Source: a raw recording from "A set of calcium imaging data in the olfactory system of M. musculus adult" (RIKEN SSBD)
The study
The dataset holds in vivo two-photon GCaMP recordings from sensory neuron cell bodies, their axon terminals in glomeruli, and mitral/tufted cells, comparing activity during nasal airflow with activity during odors at several dilutions.

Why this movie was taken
It is one of a series of short scans of the dorsal bulb, recording mitral/tufted cell dendrites in glomeruli of an anesthetized adult mouse with GCaMP3 (brighter when calcium rises). No odor is listed; breathing or airflow conditions and sniff times are unknown. Both panels show the same 509 x 56 µm strip, 0.66 µm per pixel, enlarged 3x. Top: fluorescence in gray, fixed contrast, lightly smoothed. Bottom: dF/F against the mean of the whole movie, with 5 µm blur: black no change, red +12%, yellow +32%, white +60% or more, blue -10%, cyan -20%. Because the reference is the movie's own mean, blue means below average, not necessarily inhibition. Detector offset is not subtracted, and motion and bleaching are uncorrected. There are 120 frames, 0.061 s apart, covering 0.0 to 7.3 s. No label identifies individual structures.

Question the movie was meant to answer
Without a listed odor, does fluorescence in this strip change over time, and if so where, when and with what regularity?

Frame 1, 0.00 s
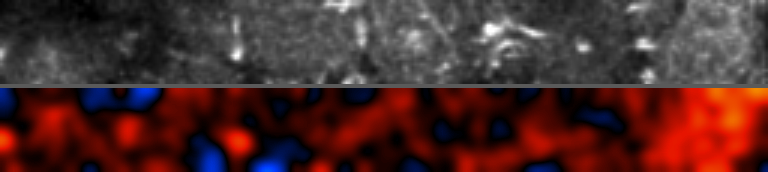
Mitral and tufted cells, the output neurons of the olfactory bulb, each send an apical dendrite into a glomerulus, where it branches into a tuft and receives glutamate from axons of sensory neurons that share one odorant receptor. Sister cells share that input and are coupled within the glomerulus, so their tufts tend to light up together as one compartment, while periglomerular and short-axon cells shape the response. GCaMP3 reports calcium entering these tufts through synaptic receptors and voltage-gated channels. It releases calcium with a time constant near 0.2 s at body temperature [PMC4630588], which smooths fast firing but can still follow slow breathing. In other work, sensory neurons respond to air pressure as well as odor [PMC8007577], and mitral and tufted cells of anesthetized mice show calcium signals locked to breathing without odor [PMC7378796]; this scan asks whether that happens here.

The strip crosses several patches of fine, mottled neuropil, probably glomeruli, separated by darker gaps and by compact bright profiles that may be labeled somata or dendrites. One large patch at one end already stands about 12% above its movie mean on average, with spots reaching about 18%, whereas the rest shows only small, scattered deviations. That shared elevation, which follows the patch's outline, suggests its tufts are in a calcium-high phase, but one frame cannot separate this from later bleaching or a slow drift.

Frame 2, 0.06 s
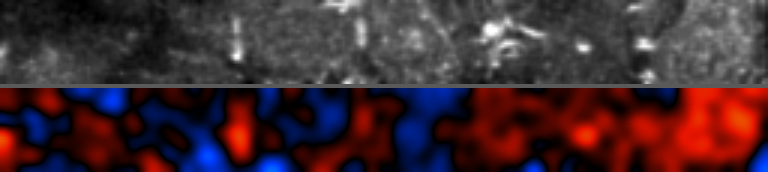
The tufts in the large end patch keep a high but already falling calcium signal: the patch averages about 9% above its movie mean, down from about 12%. Two consecutive frames agreeing across the same outline make photon noise an unlikely cause. Losing about a fifth of the elevation in 61 ms is what GCaMP3 would show if calcium entry had stopped, since it releases calcium with a time constant near 0.2 s at body temperature [PMC4630588]. Whether this is the tail of an airflow-driven response or a drift remains open.

The other glomerulus-like patches show no coordinated response, as their small deviations change sign between frames without following any patch's outline. One compact bright profile in the darker neuropil beside the end patch, possibly a soma or a dendrite cut in cross-section, goes from about 6% to about 12% above its mean. A single-frame rise in so small and sharp a structure could equally be slight brain movement, so I would not call it a calcium event yet.

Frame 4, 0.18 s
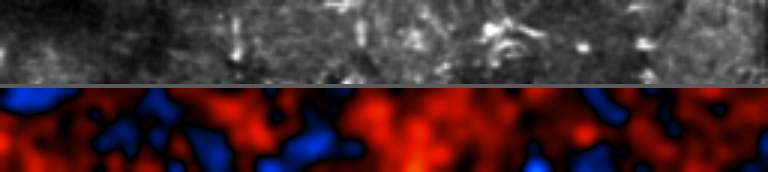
A second set of tufts appears to be switching on as the first comes down. The central glomerulus-like patch averaged about 1% below its movie mean at 0.06 s and 1% above at 0.12 s, then rose to about 9% above across the whole patch in the last 61 ms. Glutamate from sensory axons probably depolarized coupled sister tufts together, letting calcium in quickly. Its fine bright spots stay in place, arguing against sideways movement, but one frame cannot exclude a brief shift in depth.

Tufts in the large end patch fall from about 9% to 3% above their mean within 0.12 s, which makes bleaching or slow drift an unlikely sole cause. If rest lies below the movie mean, this drop is only part of their decay. Opposite changes in the two patches argue against a global brightness change and suggest that the two glomeruli are being driven separately.

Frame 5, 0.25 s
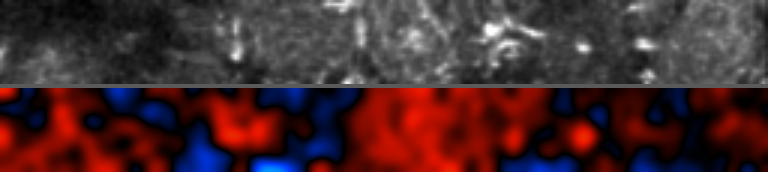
The central glomerulus's tufts hold their raised calcium, and the elevation now fills the patch more evenly, averaging about 9% above its movie mean. It stops fairly sharply at the border with the neighboring patch, where values stay mixed around the mean. A second frame with this outline strengthens the case for a shared tuft response and makes a brief depth shift less likely, as the bright profile at that border barely changes. Coupled sister cells receiving common sensory input would produce such uniformity. The fast rise has given way to no further gain, so calcium entry has probably slowed to roughly match removal, although GCaMP3's own lag may also hold the signal up.

Tufts in the large end patch drift to within about 1% of their mean, with patchy values, consistent with continued decay. The compact bright profile is still about 12% up, as it has been since 0.06 s apart from small fluctuations, still too small to separate calcium from movement. Changes at the dim opposite end look like photon noise. No rhythm can be judged yet.

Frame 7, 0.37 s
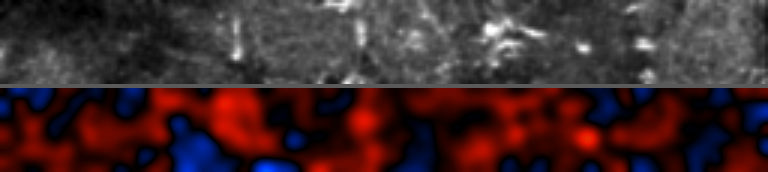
The central glomerulus's tufts lose most of their raised calcium signal, so calcium removal and indicator unbinding now seem to outpace entry. The even elevation of about 9% halves at 0.31 s, and by 0.37 s the patch averages only about 2% above its movie mean, with much of the core at or slightly below it and only spots near the borders still raised. Sensory glutamate release probably ended, perhaps helped by periglomerular inhibition, which this scan cannot show.

A fall of this speed is possible for GCaMP3 at body temperature if resting fluorescence lies below the movie mean, so that this is only partial decay. A small depth shift could add to it, and a repeat with the same outline would settle the matter better.

Tufts in the large end patch now scatter around their mean without a coordinated response. The compact bright profile stays about 11% up, which suggests sustained calcium or a lasting small displacement rather than single-frame jitter.

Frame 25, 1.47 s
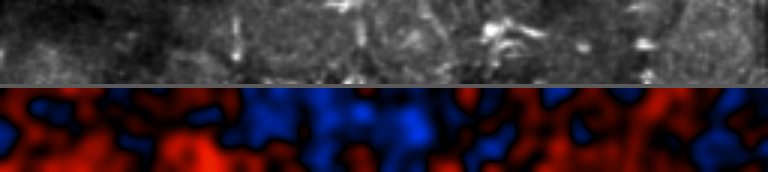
The central glomerulus's tufts pulse again and again. The patch averages peak at 0.61, 0.92 and 1.29 s, about 8 to 10% above its movie mean, and dip to about 3% below at 0.43, 0.80, 1.17 and now 1.47 s. Recurrence in the same patch supports periodic drive, probably airflow-evoked glutamate release with each breath. The troughs lie 0.31 to 0.37 s apart, nearly 3 per second, within the 2 to 4 per second breathing rate of anesthetized rodents [PMC7378796]. Each rise takes two to three frames and each fall three to four, as expected of brief calcium entry read out by a slower indicator. Bright profiles outside the patch vary only one to three percent at this rhythm, so breathing-locked movement probably adds little.

The adjoining glomerulus rises only weakly, by about 4% at 1.04 and 1.23 s, and is about 2% below its mean now. Tufts in the large end patch make one slower rise, to about 5% near 0.92 s and lasting some 0.3 s, then stay near their mean through the next central pulse. They are therefore not following the same rhythm. The compact profile fades after 0.5 s and lies slightly below its mean, still ambiguous between calcium and movement.

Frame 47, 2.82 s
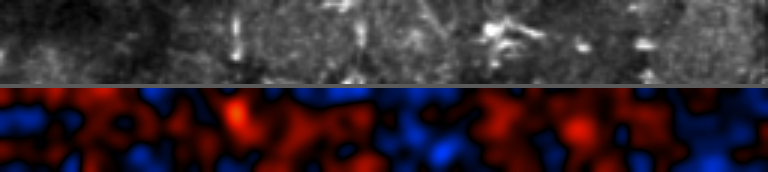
The central glomerulus's tufts complete four more pulses, so drive at roughly breathing rate continues. Peaks come at 1.59, 1.96, 2.33 and 2.70 s, four cycles in the 1.41 s since the 1.29 s peak. The 1.59 s pulse is the strongest so far, averaging about 11% above the movie mean; by 2.70 s the peak is only about 4% above. Troughs sink too, from about 3% below to 5 or 6% below, so much of this decline is a falling baseline, with the pulse itself shrinking from about 16% to 10% trough to peak. Bleaching or a slow calcium decline could lower the baseline.

The 2.70 s rise spreads past the glomerular border into tissue holding bright profiles. At 1.84 s nearly the whole strip dims, by about 2% outside the central patch, so some brightness or depth change is shared. The adjoining glomerulus sinks to about 6% below its mean at 2.15 s, recovers partly, and now rises about 2% above, just after the central peak.

Tufts in the large end patch stay 1 to 4% up from 2.09 to 2.58 s, through more than one central cycle, so this slower elevation does not share the central rhythm. An elongated profile beside the adjoining glomerulus climbs from near its mean at 2.2 s to about 12% up from 2.64 s, reflecting calcium or displacement.

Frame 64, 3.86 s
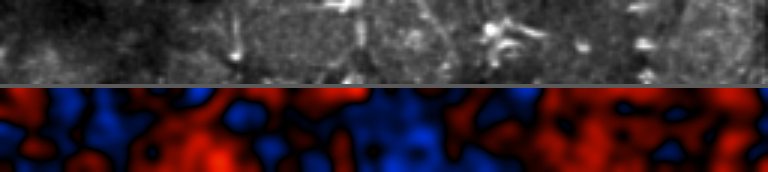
The central glomerulus's tufts keep a breathing-rate rhythm, peaking at 3.01, 3.44 and 3.74 s, three cycles in the 1.04 s since 2.70 s. The pulses sit on a lower baseline: peaks fall from about 5% above the movie mean to 1%, and the 3.25 s trough is about 9% below. The swing stays about 11 to 13% in the first two, and only the last is clearly small, at about 9%. Sensory glutamate release may vary from breath to breath.

The adjoining glomerulus now follows the same rhythm with a delay. Its tufts peak about 4 to 5% up at 3.13 and 3.56 s, each about 0.12 s after a central peak, and stop sharply at the border with the central patch, which is already below its mean. A weaker central pulse at 3.74 s brings only about a 1% rise. Different receptor input or a different mix of mitral and tufted cells could set the delay. Its drop by 3.68 s comes while the central tufts are rising, so a uniform depth shift does not explain it.

Tufts in the large end patch dip slowly to about 6% below their mean at 3.19 s and recover by 3.31 s, then stay within about 2% of it, with no rise that keeps time with the central pulses. The elongated profile has dimmed, especially at one end, so its earlier elevation was not lasting.

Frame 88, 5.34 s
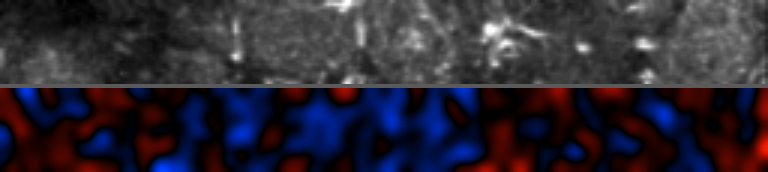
The central and adjoining glomeruli both cycle at roughly breathing rate, the adjoining one with or slightly behind the central. The central tufts peak at 4.11, 4.48, 4.91 and 5.21 s, about 2 to 4% above their movie mean, with troughs 7 to 9% below, so the pulse keeps a swing of about 10 to 12%. The 1.47 s since 3.74 s holds four cycles of about 0.37 s.

The adjoining tufts peak at 4.17, 4.54 and 4.91 s, the last reaching about 7%, as the central tufts peak or up to one frame later. They then decline more slowly, so at 5.03 s they are still about 2% up while the central ones lie about 7% below, with a sharp border between. A lag and slower decay therefore explain the opposite signs better than independent rhythms. At 5.21 s the central tufts pulse without them, so not every breath drives both.

The central tufts drop by 6% of their mean between 5.28 and 5.34 s. GCaMP3 should not fall that fast unless rest lies far below the movie mean, yet the rest of the strip hardly changes, so local movement is a better guess than a whole-field shift.

Tufts in the large end patch rise about 3 to 5% at 4.36 to 4.42 s, fall below their mean from 4.66 s and stay there until about 5.2 s, on a slower time course than the central rhythm.

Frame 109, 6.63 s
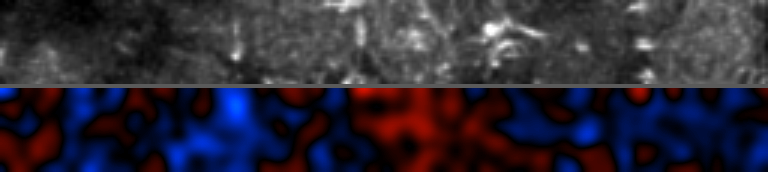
The central glomerulus's tufts still cycle at roughly breathing rate without clear run-down. Peaks at 5.58 and 5.89 s are modest, about 3% above the movie mean, but the one at 6.32 s reaches about 9% above and swings about 16% from trough to peak, as large as any earlier pulse. They reach about 8% below at 6.50 s and are about 4% above again now. The 1.11 s from 5.21 to 6.32 s holds three cycles of 0.37 s, so airflow-driven glutamate release remains the likeliest cause.

The adjoining glomerulus skips the modest pulses, sinking to about 6% below its mean at 5.89 s. With the strong one it rises to about 5% at 6.38 s, one frame after the central peak, and is still slightly up at 6.44 s when the central tufts are below their mean. Strong breaths may recruit it more reliably. Tufts in the large end patch rise about 4% at 5.64 and 6.38 to 6.44 s but not with the intervening central pulse, so they still show no steady relation to the rhythm.

The drop between 6.44 and 6.50 s, about 7% in one frame, is too fast for GCaMP3 alone unless rest lies far below the movie mean. About 2% of it is shared by the rest of the strip, so movement or a brightness change probably adds to it.

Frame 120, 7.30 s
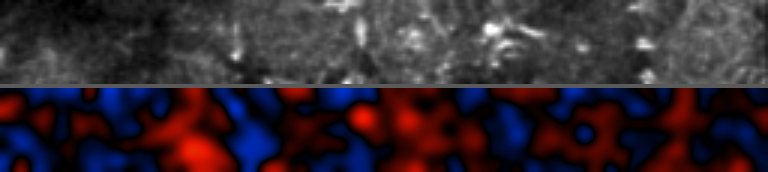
The central glomerulus's tufts go through two weaker cycles and begin a new pulse as the recording ends. From their 6.63 s peak they fall to about 6% below the movie mean at 6.87 s, rise only to about 1% above at 6.99 s, sink to about 9% below at 7.18 s, then climb from about 7% below to 3% above in the last frame. Slow fall and fast rise suit GCaMP3, probably reflecting calcium removal followed by a new breath-driven burst of glutamate. The 0.7 s from the 6.50 s trough to that at 7.18 s holds two cycles of about 0.35 s.

Neuropil between the central glomerulus and the large end patch rises to about 3% above its mean at 7.05 to 7.12 s. The end patch's tufts go from about 5% below at 7.05 s to 1 or 2% above at 7.18 to 7.24 s, while the central ones are low. These are single small rises in tissue that has not kept time with the central rhythm, so they do not show a fixed response phase; local calcium, drift or movement could each produce them. The adjoining glomerulus's tufts stay 1 to 5% below their mean until 7.24 s. The central pulses in this stretch draw no clear response from them, which fits a follower that responds on some breaths only.

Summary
Sensory neuron axons release glutamate onto the tufts of mitral and tufted cells. Sister cells in a glomerulus share this input and are coupled, so their calcium can rise as a unit, which GCaMP3 reports as brightening. Here the central glomerulus's tufts pulse throughout the recording. Their first whole-patch rise comes at 0.18 to 0.25 s, and 20 peaks follow one another about every 0.36 s (2.8 per second), with a further rise under way at 7.30 s. The swing from trough to peak is about 13% in the first 2 s, about 10 to 11% from 2.3 to 6 s, and 16% at 6.3 s. Peaks look much weaker after 2.3 s mainly because the baseline sinks by about 5%, so the pulse itself never fails. The adjoining glomerulus follows the same rhythm more weakly and on some breaths only, usually 0.06 to 0.12 s later. The large end patch's tufts start about 12% above their movie mean, fall to near it within 0.3 s, and later show only small, slower changes that do not keep time with the center. Breath-driven sensory input is the likeliest cause of the rhythm, with a little movement added.

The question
Yes, fluorescence changes without a listed odor, most regularly in the central glomerulus. Its tufts are raised at 0.25 s, below their mean at 1.47 and 5.34 s, and rising at 7.30 s, with troughs 0.31 to 0.37 s apart throughout. The rate lies within the 2 to 4 breaths per second of anesthetized rodents [PMC7378796]. The adjoining glomerulus has its clearest rises at 3.13, 3.56, 4.17, 4.91 and 6.38 s. The large end patch is clearly raised at 0.00 s but shows no detectable breathing-rate rhythm. Two other odor-free scans in the series also pulse at 2.7 to 2.9 per second in some patches and not others. The movie shows where, when and how regularly well, but without a breathing trace it cannot prove that airflow-driven calcium causes the rhythm.

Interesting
1. The central tufts keep their timing while the size of single pulses varies from about 9 to 16%. Breath strength, sensory adaptation or periglomerular inhibition could set the size; bleaching may explain part of the sinking baseline but not the strong pulse at 6.3 s. I am fairly sure of the variation, not its cause. Recording airflow, then delivering constant artificial sniffs, would test this.

2. The adjoining glomerulus trails the central one, so the two can have opposite signs across a sharp border, as at 3.56 and 5.03 s. Different receptor inputs or mitral and tufted cell timing could set such a lag; in other work tufted and mitral cells prefer different breathing phases [PMC7378796]. I am moderately sure of the lag, because its response is small and missing on some breaths. Averaging many scans aligned to inhalation would test it.

3. Most falls are within reach of GCaMP3, whose calcium release has a time constant near 0.2 s at body temperature [PMC4630588], but single-frame drops of 6 to 7% at 5.34 and 6.50 s seem too fast. Bright landmarks outside the patch vary only one or two percent at the rhythm, against about 8% in the patch, and sideways shifts are only about 0.1 µm, so movement is a small part of the signal. A calcium-insensitive red label would measure it, and blocking the nostril while the animal breathes through a tracheal tube would separate airflow from chest movement.

